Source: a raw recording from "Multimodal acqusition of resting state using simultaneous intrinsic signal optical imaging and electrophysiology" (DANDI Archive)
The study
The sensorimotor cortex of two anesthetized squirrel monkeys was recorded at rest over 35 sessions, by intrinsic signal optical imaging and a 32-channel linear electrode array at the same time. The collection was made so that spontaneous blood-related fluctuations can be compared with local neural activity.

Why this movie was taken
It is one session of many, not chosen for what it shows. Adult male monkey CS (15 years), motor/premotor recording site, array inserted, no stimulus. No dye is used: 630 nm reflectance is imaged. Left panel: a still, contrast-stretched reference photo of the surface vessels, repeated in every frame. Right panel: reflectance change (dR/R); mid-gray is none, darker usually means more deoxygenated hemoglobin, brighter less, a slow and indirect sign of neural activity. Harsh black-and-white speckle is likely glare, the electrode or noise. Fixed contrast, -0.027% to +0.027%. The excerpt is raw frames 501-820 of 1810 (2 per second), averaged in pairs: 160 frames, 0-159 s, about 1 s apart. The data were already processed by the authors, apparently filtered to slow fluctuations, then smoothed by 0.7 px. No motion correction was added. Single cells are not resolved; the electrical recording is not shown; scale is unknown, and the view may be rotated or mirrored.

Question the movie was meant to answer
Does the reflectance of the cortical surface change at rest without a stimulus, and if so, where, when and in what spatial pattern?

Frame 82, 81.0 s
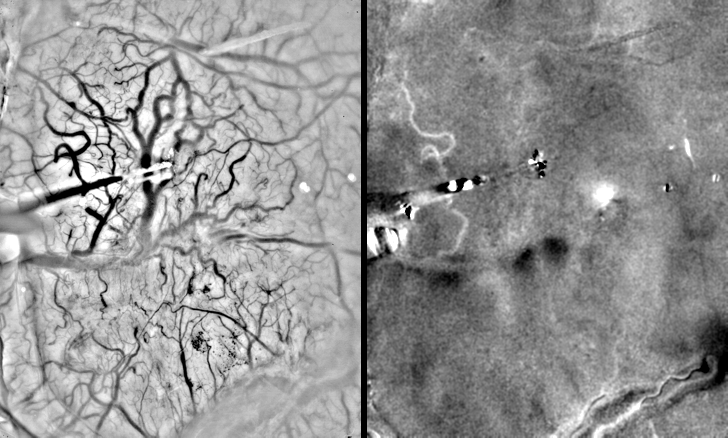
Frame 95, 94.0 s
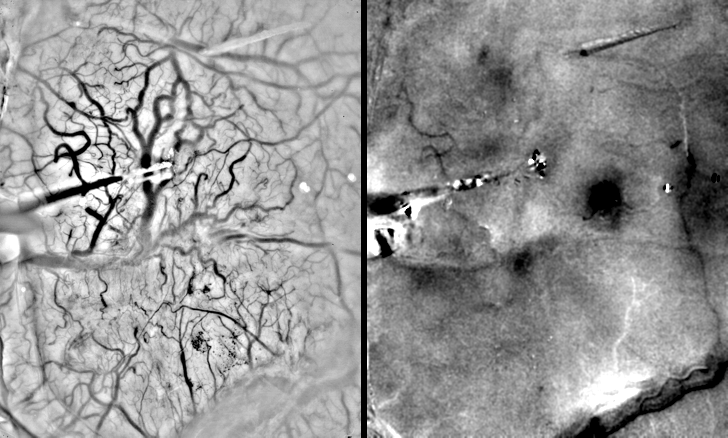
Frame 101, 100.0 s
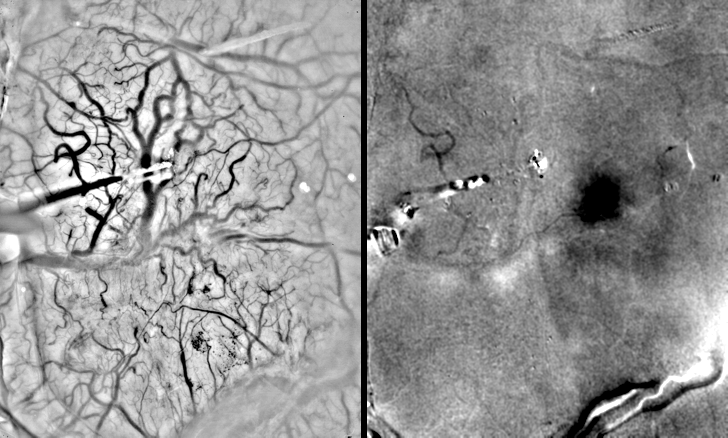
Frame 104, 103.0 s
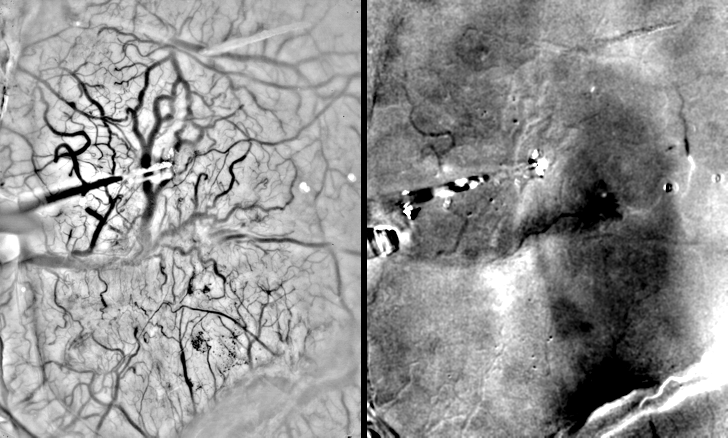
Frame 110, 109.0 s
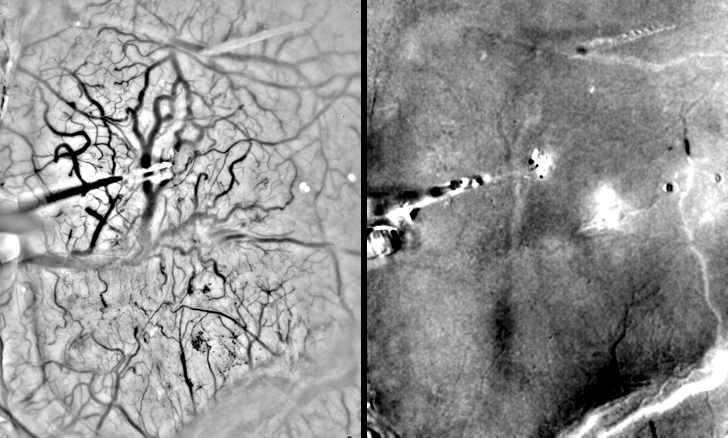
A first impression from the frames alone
Brightening appears to end and restart at one fixed point, while darkening starts at a neighbouring point. Seen: the bright patch shrinks to a compact core at 81-86 s while adjacent loops darken. A bright speck reappears at nearly the same point inside the dark focus at 103-104 s and expands to the large bright patch by 109-113 s. At 122-124 s the shrinking patch again ends as a speck there, with the loops beside it already dark. The first focus at 40 s also began nearer the loops than the core. Inference: the core could be where an arteriole dives and the loops a venular bed, so supply and drainage are separable in space. A fixed glint or fluid meniscus at the core is the main alternative.

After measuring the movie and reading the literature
Bright spot's fixed start point is not fixed
In a resting monkey's cortex a small patch of tissue brightened and darkened, and its bright phase ended and restarted at one tiny spot in only 3 of 10 reversals, all in a row; equally short runs turn up in other recordings, so the spot is not shown to be a fixed source.

The fixed point does not hold: the core is the last-bright or first-bright place in 3 of 10 reversals, and the order is opposite in 5. The tests that could identify a feeding arteriole or exclude glare, namely angiography, a second wavelength and crossed polarizers, cannot be run here.

What is real is local. Beyond the array tip a patch swings past the display range in both directions. Its vessel-poor core at (237,195) and looped vessels at (247,214) do not change together. At 82-88 s the loops darken while the core stays bright; at 104-105 s a speck appears within 1-2 pixels of the earlier one and grows; at 122-127 s the patch shrinks to the same place. But the core darkens first at 29 s, is dark alone at 15-23 s, and brightens late at 55 s; the second 'end' rebrightens at 130 s. Changing the threshold leaves the conclusion, though at one low level the core does outrank the loops in 6 of 8 crossings. Darkening starts on the loop side in 3 of 5 falls.

Such runs are not special. The same test finds a disc with three consecutive first/last-bright reversals in 4 of 5 other movies.

Could processing have made it? Clipping and thresholding turn any peaked bump into a speck at its peak, and hide true maxima. The authors' apparent slow filtering makes successive reversals dependent, so a run of three is weak evidence. Averaging frame pairs limits timing to about 1 s. The 160-s excerpt holds only ten reversals, and the reader's window holds the favourable three. A field-wide change at 99-104 s contributes to the restart: removing the surround lowers its score from 0.95 to 0.73. None of these explains the patch itself.

The best account is a small region of strong slow fluctuation with several partly independent parts. That it is blood is inferred; a connected vein co-varies, but its delay is unstable (1 versus 4 frames), so drainage order is untested.

One context fact remains: in session 855 the array and its fluid rim cover the loops, with the core outside. This is one pair in one animal. Session order is not recorded, no pre-insertion image exists here, and rat vehicle injections gave no obvious oscillation, so injury is only a possibility.

Focal, slow, internally out-of-phase oscillation is already described in human cortex (PMC6099526). The record reports nothing on this site, and no associated paper was found.

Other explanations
1) Penetrating arteriole at the core with venular loops: needs fixed order (tested, fails: 5 of 10 opposite), vessel identity (angiography or two wavelengths; cannot be run), and a visible vessel (none at the core in the reference). For it: three consecutive events within 1-2 px. About 8%.
2) Glint or motion: against, no glare or edge at the core, real glints ring, core smooth; core correlates with motion coefficients 0.05 and 0.44, core-minus-loops -0.26 and -0.12. For it: a field-wide relief-like change peaks at 99-104 s as the speck appears, and subtracting the surround weakens that event. Crossed polarizers cannot be run. About 10% as main cause; it may sharpen the restart.
3) Fluid or blood film left by the array: fits; against, signal along a connected vein. About 15%.
4) Earlier insertion injured local vessels: needs session order (not in record) and pre-insertion imaging (not available). For: overlap; dark spots at (244,225) and (258,217) here, and no evident puncture in 855 at this movie's array site, whose SD is ordinary there (43rd percentile). Against: the core lies outside the rim; only one session pair; the investigators may have chosen an active site; rat vehicle injections gave no obvious change at 1 or 48 h. If this session came before 855, it fails.
5) Local neural drive: electrical data not shown, untestable.

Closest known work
Nearest: PMC6099526 (passages opened), human cortex: slow local hemodynamic oscillations in focal sensorimotor regions, phase varying within a region, overlapping vessels oscillating separately. Same: focal, slow, internally out of phase. Differs: stationary narrow-band, spectroscopic, epilepsy patients, no array. Left as new: only a squirrel-monkey example with changing internal order, and the overlap with another session's array site. PMC12715225 (passages opened): rat vasomotion near 0.1 Hz driven by the arterial tree; larger scale, faster. PMC8270975 (passages opened): evoked onset order highly variable between vascular compartments; supports not assuming a fixed source. PMC12159494 (passages opened): LPS amplifies vasomotion at 48 h; vehicle gives no obvious change. PMC13689752 (passages opened): electrode insertion constricts microvessels within 30 min; no slow oscillation in the passages read.

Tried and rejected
Fixed start/end point over all reversals (3 of 10). Run of three as special to this site (found in 4 of 5 other movies). Unusual even within the patch? 10 of 179 discs, nine of them at the core. Motion/glint as main cause. One or two simple spatial modes (R2 0.61 and 0.72). Core-loop cross-correlation: broad peak, lag about -1 to 0 frames, uninformative. Venous lag of 2-3 s: not stable between halves. First/last centroid test: failed its positive control, replaced by a check. Registration of 853, 854, 860, 873 (best scores 0.25-0.31).

